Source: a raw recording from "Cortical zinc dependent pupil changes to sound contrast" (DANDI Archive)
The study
Awake head-fixed mice hear background sounds (dynamic random chords) of equal mean level but low or high contrast (narrow or wide spread of sound levels), while auditory cortex is imaged and the pupil filmed. The authors ask whether contrast changes pupil diameter and whether this depends on synaptic zinc, using the chelator ZX1, ACSF vehicle and mice lacking ZnT3.

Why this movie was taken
It is one of many trials, not chosen for what it shows, from a wild-type C57BL/6J female, 41 days old, with no infusion. Two-photon imaging of right auditory cortex, 5 frames/s; viral GCaMP6f (CaMKII promoter, mainly excitatory neurons) brightens as calcium rises with firing. Left: fluorescence. Right: dF/F against each pixel's 25th percentile, black -7.2% to white +41.1%; field-wide mottling there can be brain depth shift. No sound 0-4 s; chords (5-52 kHz, 25 ms each) at low contrast (50-60 dB) 4-14 s, high contrast (40-70 dB) 14-24 s; no sound from 24 s to the end, 33.8 s. Authors' motion-corrected copy, smoothed over three frames, cropped; bleaching not corrected. No scale; may be rotated or mirrored. No pupil values are given for this trial.

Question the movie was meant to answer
Does activity in the imaged field change with sound onset, contrast switch or sound offset, and if so, where and when?

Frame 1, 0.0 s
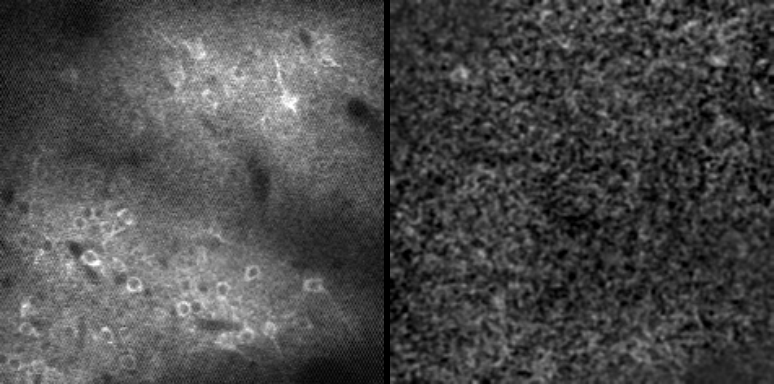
Excitatory neurons of the auditory cortex, probably in layer 2/3, are in the silent period before sound, and few show calcium above their own baseline. GCaMP6f fills the cytoplasm and is largely kept out of the nucleus, so many somata appear as rings. Their dendrites and axons mingle in the glowing neuropil between them. One bright, more solid cell extends a long dendrite-like process; it may simply express more indicator. Blood vessels contain no indicator and leave the dark oval and elongated gaps, while the broad dim band separating the two cell groups is probably the shadow of a surface vessel, so weak signals there would be hard to detect.

When these neurons fire, calcium enters through voltage-gated channels and the indicator brightens within a fraction of a second, then decays more slowly. Sound reaches them through the thalamus and local circuits, where inhibition, adaptation and zinc co-released with glutamate can adjust gain. This wild-type animal has that zinc supply intact. The chords will test responses to onset, wider level spread and offset.

For now, dF/F is mostly fine-grained noise, with small raised patches at a dim cell and near one upper-group cell, possibly sparse spontaneous firing. No coordinated population event is evident.

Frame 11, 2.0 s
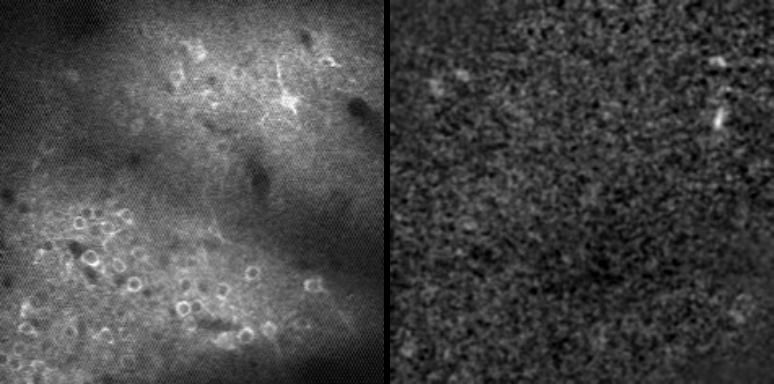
A few excitatory neurons fire sparsely before any sound, while the population as a whole stays quiet. In the upper group, the small crescent-shaped cell already noted brightens most at 1.4 to 1.6 s and is fading by 2.0 s, as expected if GCaMP6f is reporting a short spike burst whose calcium is then cleared. An elongated spot between the bright process-bearing cell and the nearby vessel climbs over the same period and is still high at 2.0 s. It lacks a clear ring-shaped soma, so it is probably a dendrite or a cell partly out of focus; a small tissue shift beside the vessel could contribute.

In the lower group, one cell at the field's edge flashes at about 0.6 s and is back in the noise by 1.0 s. A weaker rise lies along a process at the group's far end.

These staggered events look like spontaneous activity, perhaps driven by ongoing cortical input or behavioural state. Such rises already occur in silence, so one cell brightening after sound onset will not by itself show a response.

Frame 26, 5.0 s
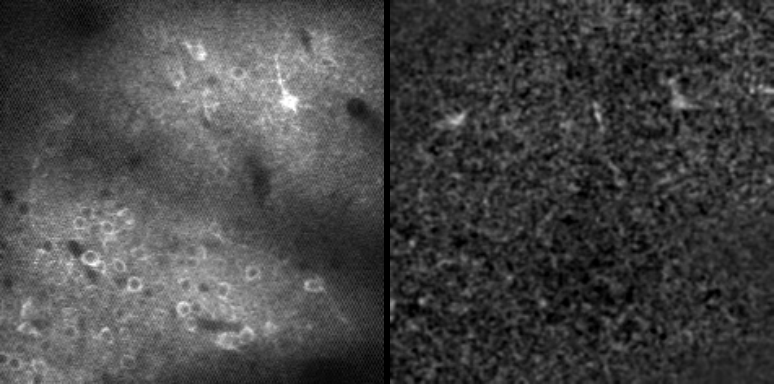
One excitatory neuron at the edge of the lower group, the same cell that flashed at 0.6 s, fires a stronger, brief burst in silence: its soma is barely raised at 2.0 s, reaches the top of the dF/F scale at 2.4 s and is nearly back to baseline by 3.0 s. Its neighbours do not join in, so this is probably sparse spontaneous spiking.

Low-contrast chords start at 4.0 s, and no coordinated rise is visible through 5.0 s. Instead, some activity present in silence stops: the crescent-shaped cell and a dim cell beside the upper group are still raised at 4.0 s and both sink into the noise by about 4.8 s. Sound suppresses some auditory cortical neurons (PMC2214813), and the crescent cell's dark nucleus stays visible as its cytoplasm dims, so it may really have fallen silent. Focus confounds this: the process-bearing cell brightens weakly from about 4.0 s, thin processes appear by 5.0 s and several lower-group rings lose definition, so the brain probably shifted in depth at the same moment. A different dim cell beside the upper group is just becoming raised at 5.0 s.

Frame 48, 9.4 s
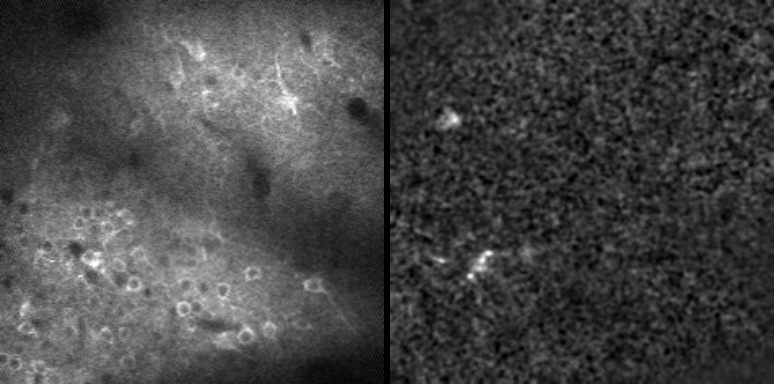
One dim excitatory neuron beside the upper group becomes strongly active during the low-contrast chords, while the population shows no coordinated response. Its soma starts to rise about 0.8 s after sound onset, climbs for almost 2 s to a peak of about 90% near 6.6 to 6.8 s, beyond the dF/F display, and has declined to about 33% at 9.4 s. GCaMP6f rises and decays faster around a single burst, so repeated firing probably builds and sustains this signal. A drive from sound is possible, but one cell in one trial cannot separate it from spontaneous activity.

In the lower group, a second, faint soma is raised from about 5.6 s and stays 10 to 20% above baseline, probably from weak firing. Beside it a beaded diagonal structure appears by 7.2 s and strengthens through 9.4 s across a bright ring-shaped cell, whose dark nucleus becomes obscured. This could be calcium in a dendrite, but a depth change is at least as likely: the process-bearing cell now looks thinner and spikier. That cell's weak rise has gone by 5.8 s, making a sustained response to the chords unlikely.

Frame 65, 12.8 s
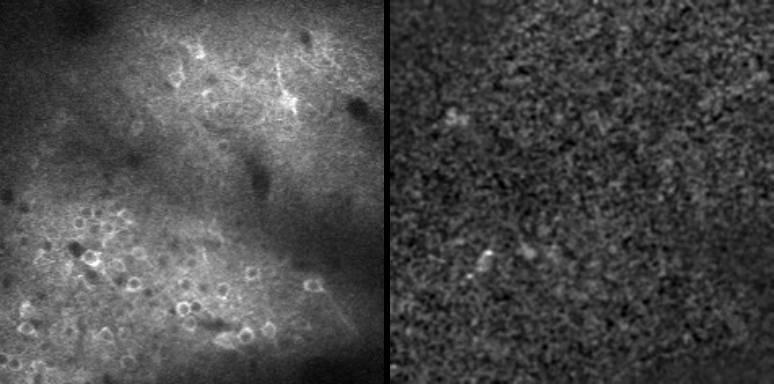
The excitatory population stays quiet late in the low-contrast chords, with no coordinated rise before the switch at 14 s. The dim neuron beside the upper group continues its slow decline but remains about 20% above baseline at 12.8 s. Its activity has probably dwindled to occasional spikes, although slow calcium clearance or a lasting change in focus could also keep it raised.

In the lower group, the beaded structure fades from 9.4 s, is almost gone by 11.2 to 12.2 s, then returns in the same place at 12.8 s. The dark nucleus of the ring-shaped cell it crosses clears as it fades. The thin fragment beside it also fades and faintly returns, while upper-group cells change clarity. This favours a dendrite moving in and out of the focal plane, though repeated dendritic calcium remains possible.

The faint soma beside the beads stays weakly raised until about 10.4 s, falls to under half of that by 11.0 s and partly recovers by 12.6 to 12.8 s. It may be a weakly active neuron, but its dip and return with the beads keep a depth shift plausible.

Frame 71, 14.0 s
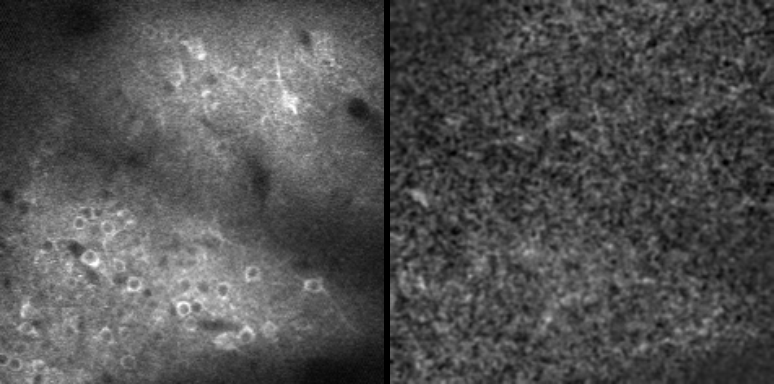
The excitatory network begins a weak, diffuse rise at the contrast switch: mean dF/F across the lower group, 2 to 3% at 13.4 to 13.6 s, reaches 5% at 13.8 s and 7% at 14.0 s, while the upper group gains less. The rise spreads through neuropil rather than filling particular somata, as shared synaptic and axonal activity would. It is too early and too large at 13.8 s to be only smoothing spillover from 14.0 s, so either the frame clock runs slightly late or part of it is not driven by the switch. Several lower-group rings blur as faint new rings appear in the upper group, so a depth shift probably contributes too.

The dim neuron beside the upper group is fading but still about 12% above baseline at 13.8 to 14.0 s. The beaded structure fades through 13.4 s and is nearly lost by 14.0 s, still compatible with a dendrite leaving focus. A row of tiny spots below the upper group peaks at 13.4 s and vanishes by 13.8 s; it may be a brief signal along a fine process, but noise or motion is possible.

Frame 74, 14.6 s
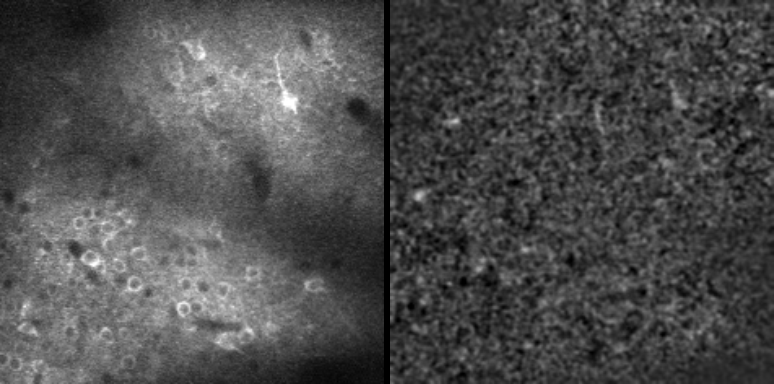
The excitatory network gives a small transient at the switch to high contrast: diffuse dF/F in the lower group stays near 7% at 14.0 to 14.2 s and eases to about 4% by 14.6 s, still above the 1 to 3% of the low-contrast period. Both other low-to-high recordings in this study also brighten around the switch, which favours some real network activity. Depth shifts too: by 14.4 s the upper process-bearing cell gains a sharp, continuous process while a ring-shaped cell at the lower group's far end loses its long thin one, so the size of the neural part is uncertain.

One neuron at the near end of the lower group gives a brief, strong signal. It is already raised at 14.0 s, brightest at about 40% at 14.2 to 14.4 s and fading by 14.6 s, a time course GCaMP6f would give for a short burst. Its tapering tail at 14.2 s suggests a soma with a proximal dendrite. Allowing for the three-frame smoothing, its rise fits a start just after the switch, but similar flashes occurred in silence. The thin dF/F streaks in the upper group are probably focus.

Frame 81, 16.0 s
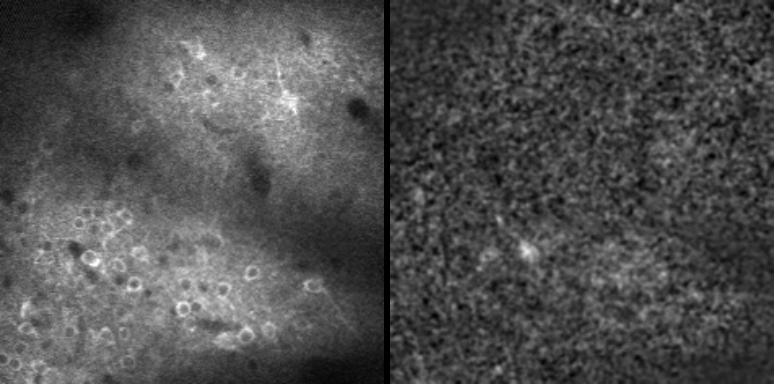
One excitatory neuron in the lower group, already weakly active during low contrast, fires harder from about 0.8 s after the switch to high contrast. Its soma is near its earlier level of about 15% at 14.6 s, peaks near 37% at 15.2 s, dims by 15.6 to 15.8 s and brightens again at 16.0 s, probably from repeated spiking. At 15.2 s thin, partly beaded processes extend from it, suggesting that calcium also rises in its dendrites. Cortical sound responses usually begin within tens of milliseconds, so this delay argues against a direct switch transient, though slower integration of high-contrast sound or spontaneous firing is possible.

Diffuse dF/F in the lower neuropil does not return to its low-contrast level: it fluctuates between about 4 and 6% through 16.0 s. Sustained network activity could do this, but by 16.0 s the lower far-end cell has regained its long process and the upper process-bearing cell has blurred, reversing the earlier focus change, so depth accounts for some of the fluctuation.

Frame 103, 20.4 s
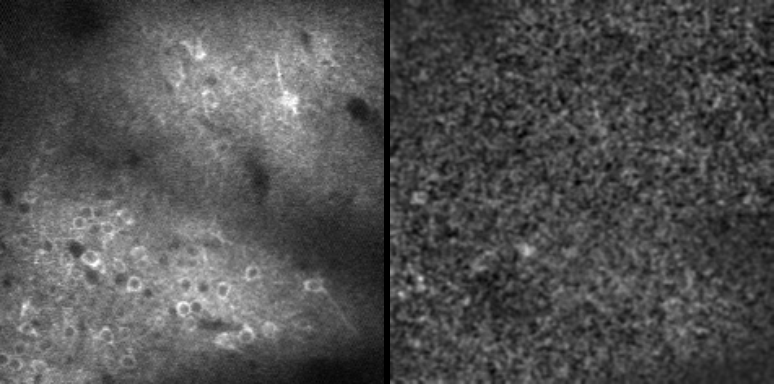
One excitatory neuron in the lower group keeps firing through the high-contrast chords, above a diffuse neuropil signal that also stays raised. Its soma peaks near 50% at 16.6 s and again at 17.6 s, weakens by 18.2 s, is about half as bright at 19.0 s, recovers slightly at 19.6 s and is still clearly raised at 20.4 s. GCaMP6f would usually decay sooner after one burst, so repeated, dwindling spiking is probable. High-contrast sound may be driving it, but it was weakly active in low contrast too, so one trial cannot establish contrast sensitivity.

The near-end neuron that flashed at the switch fires again, peaking at 19.0 s and fading by 19.6 s. This second burst, 5 s after any transition, weakens the idea that the switch caused its first.

The lower neuropil averages about 5% through this interval, several times its low-contrast level, so a sustained contrast response is possible. The active neuron's visible processes change and the beaded structure beside it comes and goes, so a lasting depth offset could also hold the signal up.

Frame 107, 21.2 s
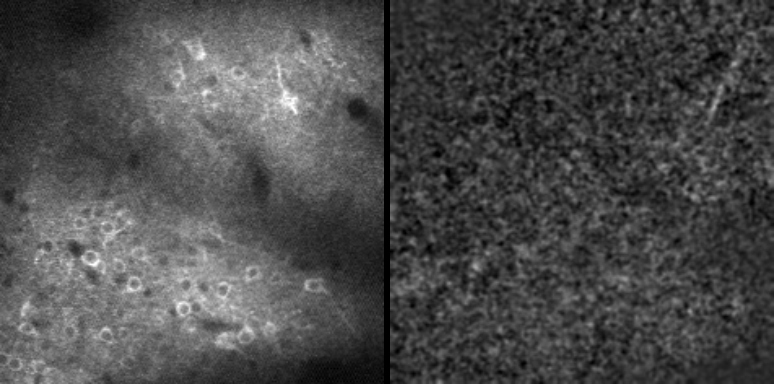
One lower-group excitatory neuron, probably the one most active since shortly after the switch, gives a last modest rise and then drops, still without a coordinated burst. Its soma strengthens slightly at 20.6 to 20.8 s, dims at 21.0 s and by 21.2 s is back to about its weak low-contrast level. GCaMP6f can fall this fast when spiking stops, but a focus change probably contributes. The diffuse lower-group signal stays raised at about 5 to 7%.

The focus change is supported by several upper-group rings sharpening by 21.2 s as the lower far-end cell's long process shortens and fades. Over the same interval, a thin straight process beyond the process-bearing cell, near the vessel, emerges as spots at 20.6 s, becomes a line by 20.8 to 21.0 s and weakens at 21.2 s. It could be a dendrite with raised calcium, but no active soma is seen to join it, so a dendrite entering the focal plane is more likely. Nothing here is tied to a sound transition.

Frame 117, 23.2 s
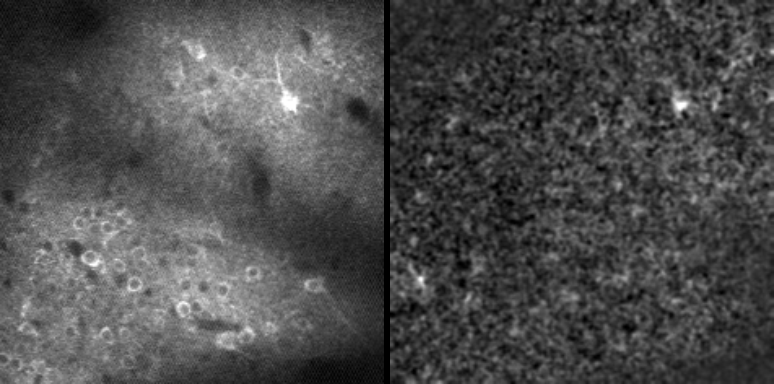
The upper process-bearing neuron probably begins firing late in the high-contrast chords, without a coordinated population burst. Its soma is barely raised at 22.6 s, clear at 22.8 s and strongest at 23.0 to 23.2 s. The rise fits calcium entry during repeated spikes, but a focus change may exaggerate it: by 23.2 s the soma is fuller and less spiky, while nearby rings blur and thin processes appear between them. The rise starts almost 9 s after the switch and before the sound ends, so it is neither a switch transient nor an offset response. The dim neuron that was active in low contrast is also weakly raised again around 23.0 s.

At the lower group's edge, a small structure rises faintly at 21.8 s, stays raised through 22.8 s and becomes compact and tailed by 23.2 s. This may be a weakly active small soma or proximal dendrite, with focus sharpening its shape.

The straight process near the vessel is gone by 21.6 s, and a differently oriented one at the field edge shows only briefly, at 21.6 to 21.8 s. Dendrites passing through the focal plane remain the likelier explanation.

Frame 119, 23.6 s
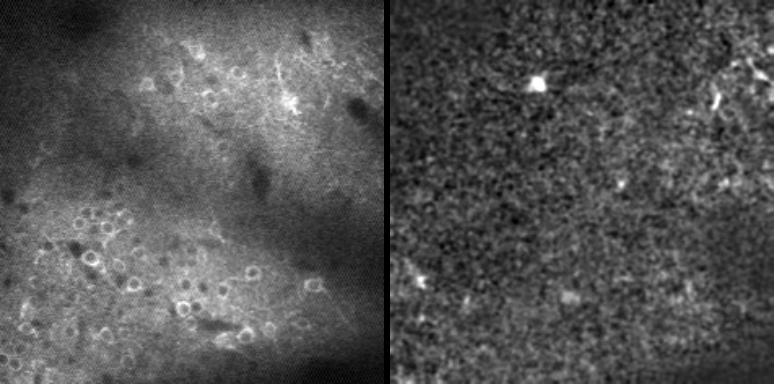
The excitatory network starts to brighten just before sound offset: diffuse dF/F climbs from about 4.5 to 5% at 23.2 s to more than 7% in both cell groups by 23.6 s. At the same time one neuron beside the upper group, silent until now, brightens abruptly. Its soma is undetectable at 23.2 s, faint at 23.4 s and near the top of the dF/F scale at 23.6 s, consistent with a spike burst. Sound continues until 24.0 s, so neither change can be an offset response unless the frame clock is late by several frames; a change in behavioural state is possible.

Focus also shifts: rings near the active cell sharpen, but none gains a comparable signal, which favours some real firing there. The process-bearing neuron loses most of its raised signal by 23.4 s and looks spiky again by 23.6 s, faster than GCaMP6f would usually decay after sustained firing, so I now think focus explains more of its earlier rise than spiking. Short processes beyond it, toward the vessel and field edge, strengthen as it fades, probably dendrites entering the focal plane. The small structure at the lower group's edge stays raised.

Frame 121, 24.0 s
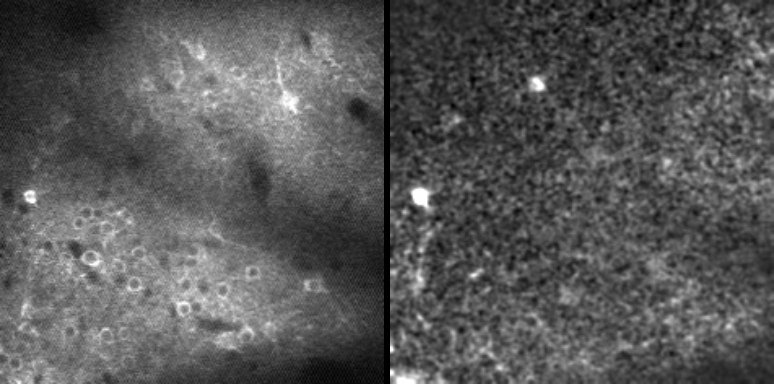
The excitatory network reaches a field-wide rise as the sound ends: diffuse dF/F in the lower group is about 9.5% at 24.0 s, roughly twice its high-contrast level and still growing. Within it, the near-end neuron that flashed at 14.2 and 19.0 s starts its strongest burst. It is unchanged at 23.6 s, clear at 23.8 s and about 140% above baseline by 24.0 s, when it fills its dark nucleus in raw fluorescence. The size of its 23.8 s signal fits smoothing spillover from a burst starting in the 24.0 s frame, so an offset response is plausible for this cell, whereas the diffuse rise began about half a second earlier. A second saturated patch grows at the field corner, cut off by the edge.

Focus also shifts by 24.0 s: upper-group rings blur, the short processes near the vessel vanish and the process-bearing cell regains its continuous process, so depth may add to the diffuse signal. A beaded process now runs from near the active soma to the small edge structure; it may be the neuron's dendrite or one entering focus. The upper neuron active since 23.4 s is already dimming.

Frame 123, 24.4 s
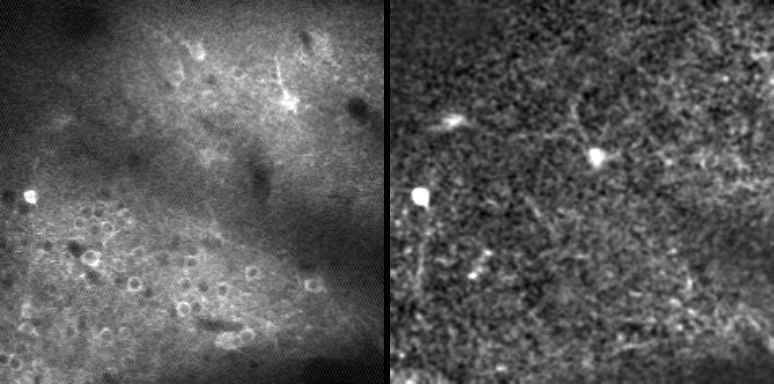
The excitatory network peaks just after sound offset: diffuse dF/F in the lower group is highest at 24.2 s, near 10%, and up to five separate soma-sized sites are active together, more than at any earlier time. An offset response is now the likeliest reading. Such responses are common in mouse auditory cortex (PMC8673837), and three of five other recordings from this study show a clear field-wide rise at the same moment. Part of this rise began before 24.0 s, so behavioural state or depth must also contribute.

A neuron in the dim zone beside the upper group joins: its soma is barely raised at 24.0 s, strong at 24.2 s and brighter at 24.4 s, with fine branching processes raised alongside it, so spikes probably carry calcium into its dendrites. The dim neuron that dominated the low-contrast period also fires again, doubling from 24.0 to 24.2 s and peaking at 24.4 s, while the near-end neuron stays saturated.

Focus is still shifting: the beaded structure across the ring-shaped cell returns, and an oblique process fades. The upper neuron active since 23.4 s and the corner patch drop by 24.4 s.

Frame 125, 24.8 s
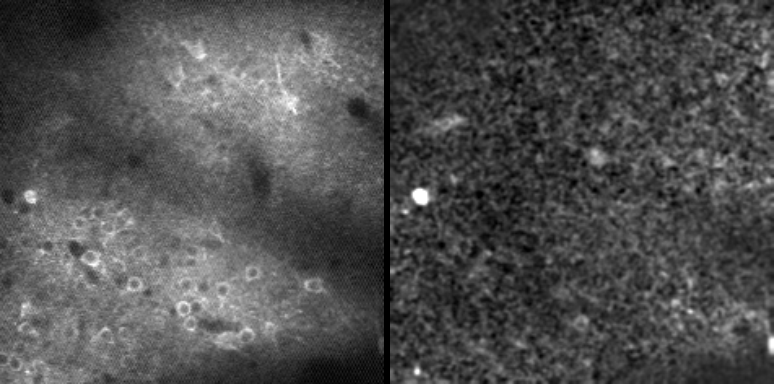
The excitatory network is already relaxing from its offset peak: diffuse dF/F in the lower group falls from nearly 9% at 24.4 s to about 5% at 24.8 s, while the active neurons fall silent at different times. The dim-zone neuron keeps a strong somatic signal through 24.6 s but is weak by 24.8 s, while its fine processes are already lost at 24.6 s. GCaMP6f decay after a short burst could give this, with small dendrites clearing calcium faster than the soma, though focus probably steepens the drop. The dim neuron of the low-contrast period fades in parallel. The near-end neuron still saturates dF/F, but its raw signal has dropped by about a third from its 24.2 s peak, so its calcium is falling beyond what that scale can show.

Lower-group rings sharpen by 24.8 s, and one appears as a complete ring in both raw fluorescence and dF/F as the beaded structure and a nearby process fade. This favours another depth shift over new firing. A spot at the far field edge strengthens to saturation by 24.8 s; it may be an active cell or edge motion.

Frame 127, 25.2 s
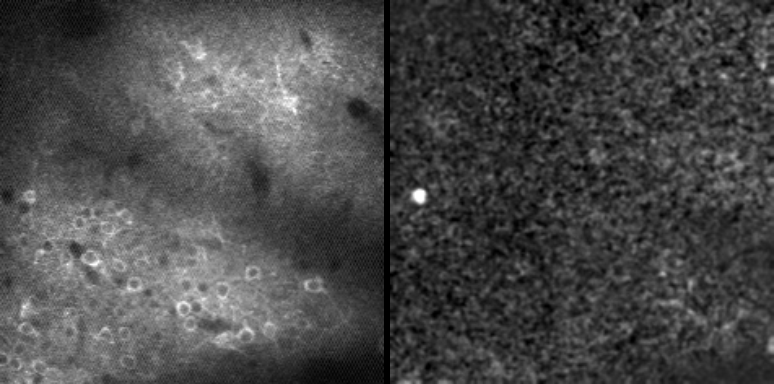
The excitatory network is returning to rest, and no new cells join by 1.2 s into silence. Diffuse dF/F in the lower group drops to about 3% at 25.2 s, below the level it held during the high-contrast chords, so the raised state of that period ends with the sound. The dim-zone neuron is barely above noise at 25.0 s and essentially lost by 25.2 s, while the dim neuron of the low-contrast period breaks up and fades. The near-end neuron still saturates dF/F, but its patch shrinks and its raw fluorescence falls steadily until a faint ring replaces the filled soma. This fits calcium being pumped out after a large burst, with little or no further spiking.

The far-edge spot drops from saturation only between 25.0 and 25.2 s; such an abrupt fall at the border suggests edge motion more than calcium clearance. At the lower group's far end, scattered spots give way to thin, branching lines without an active soma, probably dendrites entering focus. The activity around offset therefore lasted about 2 s, involving widespread neuropil but only a few strongly firing somata.

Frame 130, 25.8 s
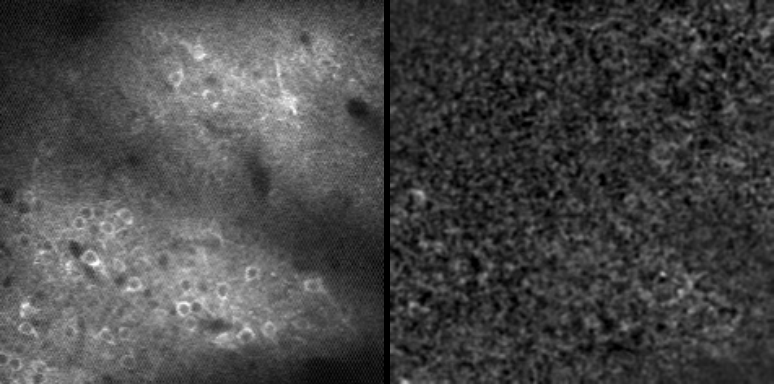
The strongest lower-group neuron now completes its return toward baseline, ending the activity that began around sound offset. Its dF/F patch still saturates at 25.2 s, shrinks and dims through 25.4 and 25.6 s, and is only a faint crescent by 25.8 s. This smooth fall suggests that spiking has largely stopped and calcium is being cleared, at a rate plausible for GCaMP6f.

Depth probably still shifts as well: by 25.8 s several upper-group rings sharpen, while the process-bearing neuron dips slightly below its own baseline. A very faint ring also appears below that neuron, more likely a soma entering focus than a cell starting to fire. At the lower group's far end, the branching lines break into spots that linger beside no active soma, which still favours dendrites crossing the focal plane.

No new burst is evident by 1.8 s into silence, so no delayed population-wide offset response has emerged.

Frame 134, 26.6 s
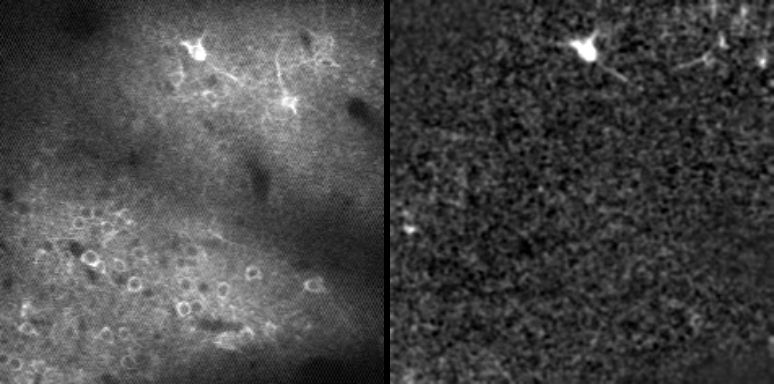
One upper-group excitatory neuron fires what is probably a strong burst of spikes in silence, while the wider population stays quiet. Its soma is at baseline at 26.2 s, slightly raised at 26.4 s and saturates dF/F by 26.6 s, when it is also the brightest cell in raw fluorescence, although its relative rise is smaller than that of the near-end neuron at offset. Short processes and a longer dendrite-like one brighten with it, so calcium probably rises in its dendrites too. Starting about 2.4 s after sound offset, this is too late for a direct offset response and more likely spontaneous.

Focus also shifts by 26.6 s: many lower-group rings blur, the process-bearing neuron's process becomes continuous, and a branched process appears beyond it. That branch is probably a dendrite entering focus, but the burst is too large and cell-specific for focus alone.

A compact structure at the lower group's edge rises at 26.2 s, peaks at 26.4 s and is dimming by 26.6 s, possibly a separate short burst.

